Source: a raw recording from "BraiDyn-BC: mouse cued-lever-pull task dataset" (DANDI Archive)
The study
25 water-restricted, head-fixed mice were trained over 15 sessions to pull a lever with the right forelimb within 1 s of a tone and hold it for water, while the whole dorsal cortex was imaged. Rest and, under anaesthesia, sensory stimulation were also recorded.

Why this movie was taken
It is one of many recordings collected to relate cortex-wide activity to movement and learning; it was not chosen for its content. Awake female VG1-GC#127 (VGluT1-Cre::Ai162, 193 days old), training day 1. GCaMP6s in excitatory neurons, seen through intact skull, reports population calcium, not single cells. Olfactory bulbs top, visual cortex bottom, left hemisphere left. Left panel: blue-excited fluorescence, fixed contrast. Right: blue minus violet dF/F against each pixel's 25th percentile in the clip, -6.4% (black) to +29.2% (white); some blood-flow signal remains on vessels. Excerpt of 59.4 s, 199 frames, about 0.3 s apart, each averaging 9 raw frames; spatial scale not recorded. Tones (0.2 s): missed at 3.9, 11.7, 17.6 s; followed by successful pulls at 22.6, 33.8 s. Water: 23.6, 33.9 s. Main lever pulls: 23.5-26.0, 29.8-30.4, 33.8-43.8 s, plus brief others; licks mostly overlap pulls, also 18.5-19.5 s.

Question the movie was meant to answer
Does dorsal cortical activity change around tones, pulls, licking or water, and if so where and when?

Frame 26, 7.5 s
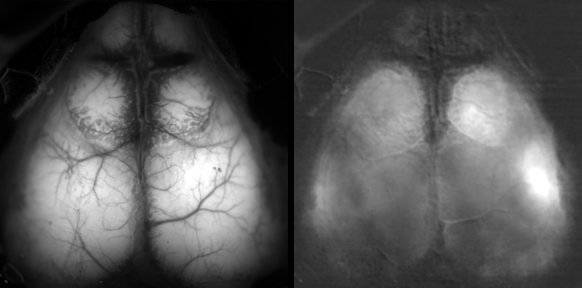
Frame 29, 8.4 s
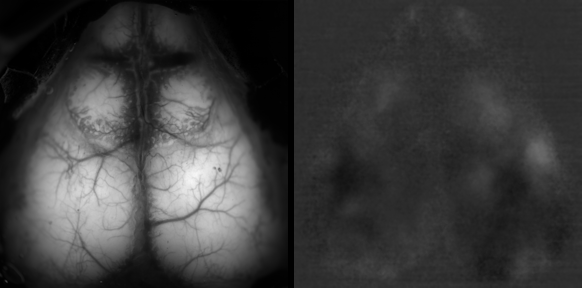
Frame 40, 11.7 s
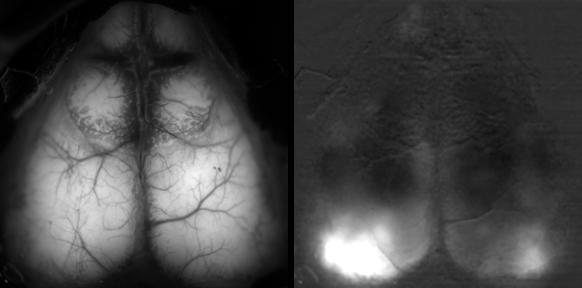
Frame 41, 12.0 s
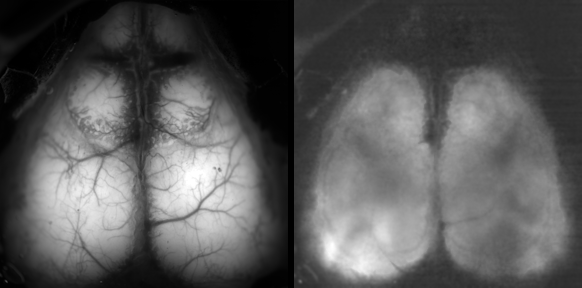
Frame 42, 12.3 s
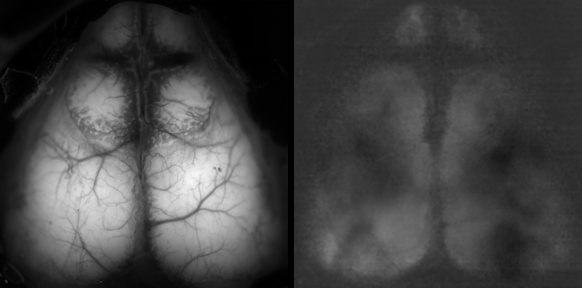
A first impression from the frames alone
Visual event becomes a bilateral cortex-wide burst, then collapses faster than the sensor should allow. Seen: one frame after the left visual ignition nearly all dorsal cortex is raised by about 10-15%. By the next frame, somatosensory and anterolateral areas are within 1-2% of baseline. The olfactory bulbs and sinus do not join in. Established: GCaMP6s half-decay is several tenths of a second, so a loss of four-fifths or more within about 0.3 s is too fast for passive decay. Inference: something besides calcium clearance contributes, such as fast blood absorption, a brief optical component or averaging effects. A quiet-state burst or a hypersynchronous discharge could be the source. Bursts of similar duration occur in this mouse at rest on day 7 according to the notes.

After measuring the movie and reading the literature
Brief cortex-wide burst after left visual flare
In one still, awake mouse, a flare in the left visual cortex was followed within about 0.3 s by a rise over almost the whole cortical surface, which then dropped below its starting level; the drop does not need an optical trick, and similar short bursts occur in other recordings, but the cause was not tested.

What cannot be tested here comes first: there is no electrical recording, no 30 Hz trace and no eye video, so the cause of this event is inferred.

What is seen is clear. At 11.7-12.0 s the left visual cortex brightens by 26%, the right by 5%, the front two-thirds of cortex by 1%. One frame later the whole cortical mask is raised, by about 13% on average. In the next frame lateral somatosensory cortex is within 2% of baseline while left visual and retrosplenial cortex still hold about 6%. Activity then sinks below its earlier level, which the reader did not mention.

The signal is very probably neural. It is in raw blue, the olfactory bulbs stay flat, estimated violet changes by less than 1 point during the fall, and no frame shift is found. Off-brain pixels brighten too, but as scattered brain light does throughout the movie.

The reader's inference that something besides calcium must speed the fall is not supported. Cortex is heading for a lower floor; measured to it, signal halves in about 0.2-0.26 s (inference). That is quicker than the average published for GCaMP6s in transgenic visual cortex, 360 ms, but within its spread of 300 ms. Four rest bursts of the same mouse fall by more in one frame. The 0.3 s averaging limits any tighter statement.

Similar brief bursts number 25 in five of six clips; 18 are away from pulls and licks, 12 of them in one rest clip. This resembles up-then-down states described in sedated or anaesthetised mice and noted in quiet waking. Evidence against a simple quiet-state account: body load at the other bursts is not below its usual level. An interictal-like discharge remains possible; the dataset paper says it saw no such activity, and the visual start is unlike the published events.

The visual start is unusual: 4 of 18 bursts away from behaviour show a clear visual lead. Strong left-dominant flares were followed by a cortex-wide rise in 5 of 5 cases and balanced flares in 0 of 14, but two of the five coincide with a pull or lick, only two mice contribute, the cut-offs were set afterwards, and at a lower threshold it is 5 of 8. A one-sided cue such as the right eye opening, or a small startle hinted at by ripple in frame 40, could explain it. The tone falls in the same frame, but similar sequences occur without tones.

The nearest paper opened is PMC9722264. What is left as new is modest: awake, one-sided visual starts of a known kind of burst.

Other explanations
(a) Interictal-like discharge of the GCaMP line, about 0.2. For: brief, large, bilateral, about 0.2 Hz at rest, short high-prominence points in the rest clip; PMC5604087 gives >10% dF/F at about 0.1-0.5 Hz, and 1 of 5 Slc17a7;Camk2a;Ai93 mice had them. Against: amplitude no larger than pull responses in the main movie, maps vary, visual start whereas theirs were anterolateral and typically absent from visual cortex, and the authors report none. Deciding test, LFP, cannot be run.
(b) Movement- or arousal-linked event not caught by lever and lick sensors (small startle, eye opening, blink), about 0.2 as the sole cause; also a possible trigger of the main reading. For: ripple at frame 40, left-visual dominance, load not low at most other bursts. Against: lowest load in the main clip. Test needs video.
(c) Response to the missed tone at 11.7 s, about 0.1 as a trigger. For: same frame; a left-visual ignition also falls at the 42.2 s tone on day 7. Against: tones at 3.9 and 17.6 s gave no such event; rest and mouse 66 examples had no recorded tone.
(d) Ordinary pull response: no pull or lick for 1.7 s, but 7 of the 25 brief bursts in the set are at pulls or licks.
(e) Fast blood absorption, lamp or motion making the fall: under 0.05.
(f) Processing: correction, saturation or clip excerpting cannot create it, because it is in unsaturated blue (128 saturated pixels at frame 40 only). Averaging 9 frames blurs timing, hides spread order and can shape the apparent decay.

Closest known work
Nearest: PMC9722264 (opened, passages): wide-field GCaMP6 including Emx1-Cre x Ai162; slow-wave state with bursts alternating with silence; direction of stimulus-elicited waves depends on modality; no epileptiform activity seen. Same: reporter, cortex-wide burst then silence. Differs: isoflurane or sedation; here awake and without a known stimulus.
PMC5401891 (opened, passages): voltage imaging of global wave events from anaesthesia toward waking, with a visual-to-motor motif that increases toward awakening. Differs: voltage sensor, sedation.
PMC5604087 (opened, passages): interictal-like events in GCaMP6 lines. Same: brief, large, bilateral. Differs: anterolateral, LFP-confirmed, mostly Emx1;Ai93.
PMC7835516 (opened, passages): burst suppression starts at a variable focus and spreads within about 100 ms. Differs: isoflurane, rat, dye.
PMC5550430 (opened, passages): drug-induced V1 interictal events stay local. Differs: here the whole cortex follows.
PMC4177405 (opened, passages): GCaMP6s half-decay.
PMC9905016 (not opened, abstract only): sound-evoked V1 activity explained by small body movements.
Left as new: only that single awake examples start with a strongly one-sided visual flare.

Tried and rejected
Exponential fits of decay (degenerate at 0.3 s frames). Decay to the pre-event level (poor fit because of the trough). Lamp flash, motion, violet subtraction and off-brain deflection as cause. Tone as a general trigger (most tones gave no such event). Prominence-width plot as an epileptiform test (bins too coarse). Low body load as a general marker of the bursts (not supported). Visual lead as a general feature of the bursts (4 of 18). Literature search for blink- or eye-movement-evoked cortex-wide bursts: nothing direct in one search.

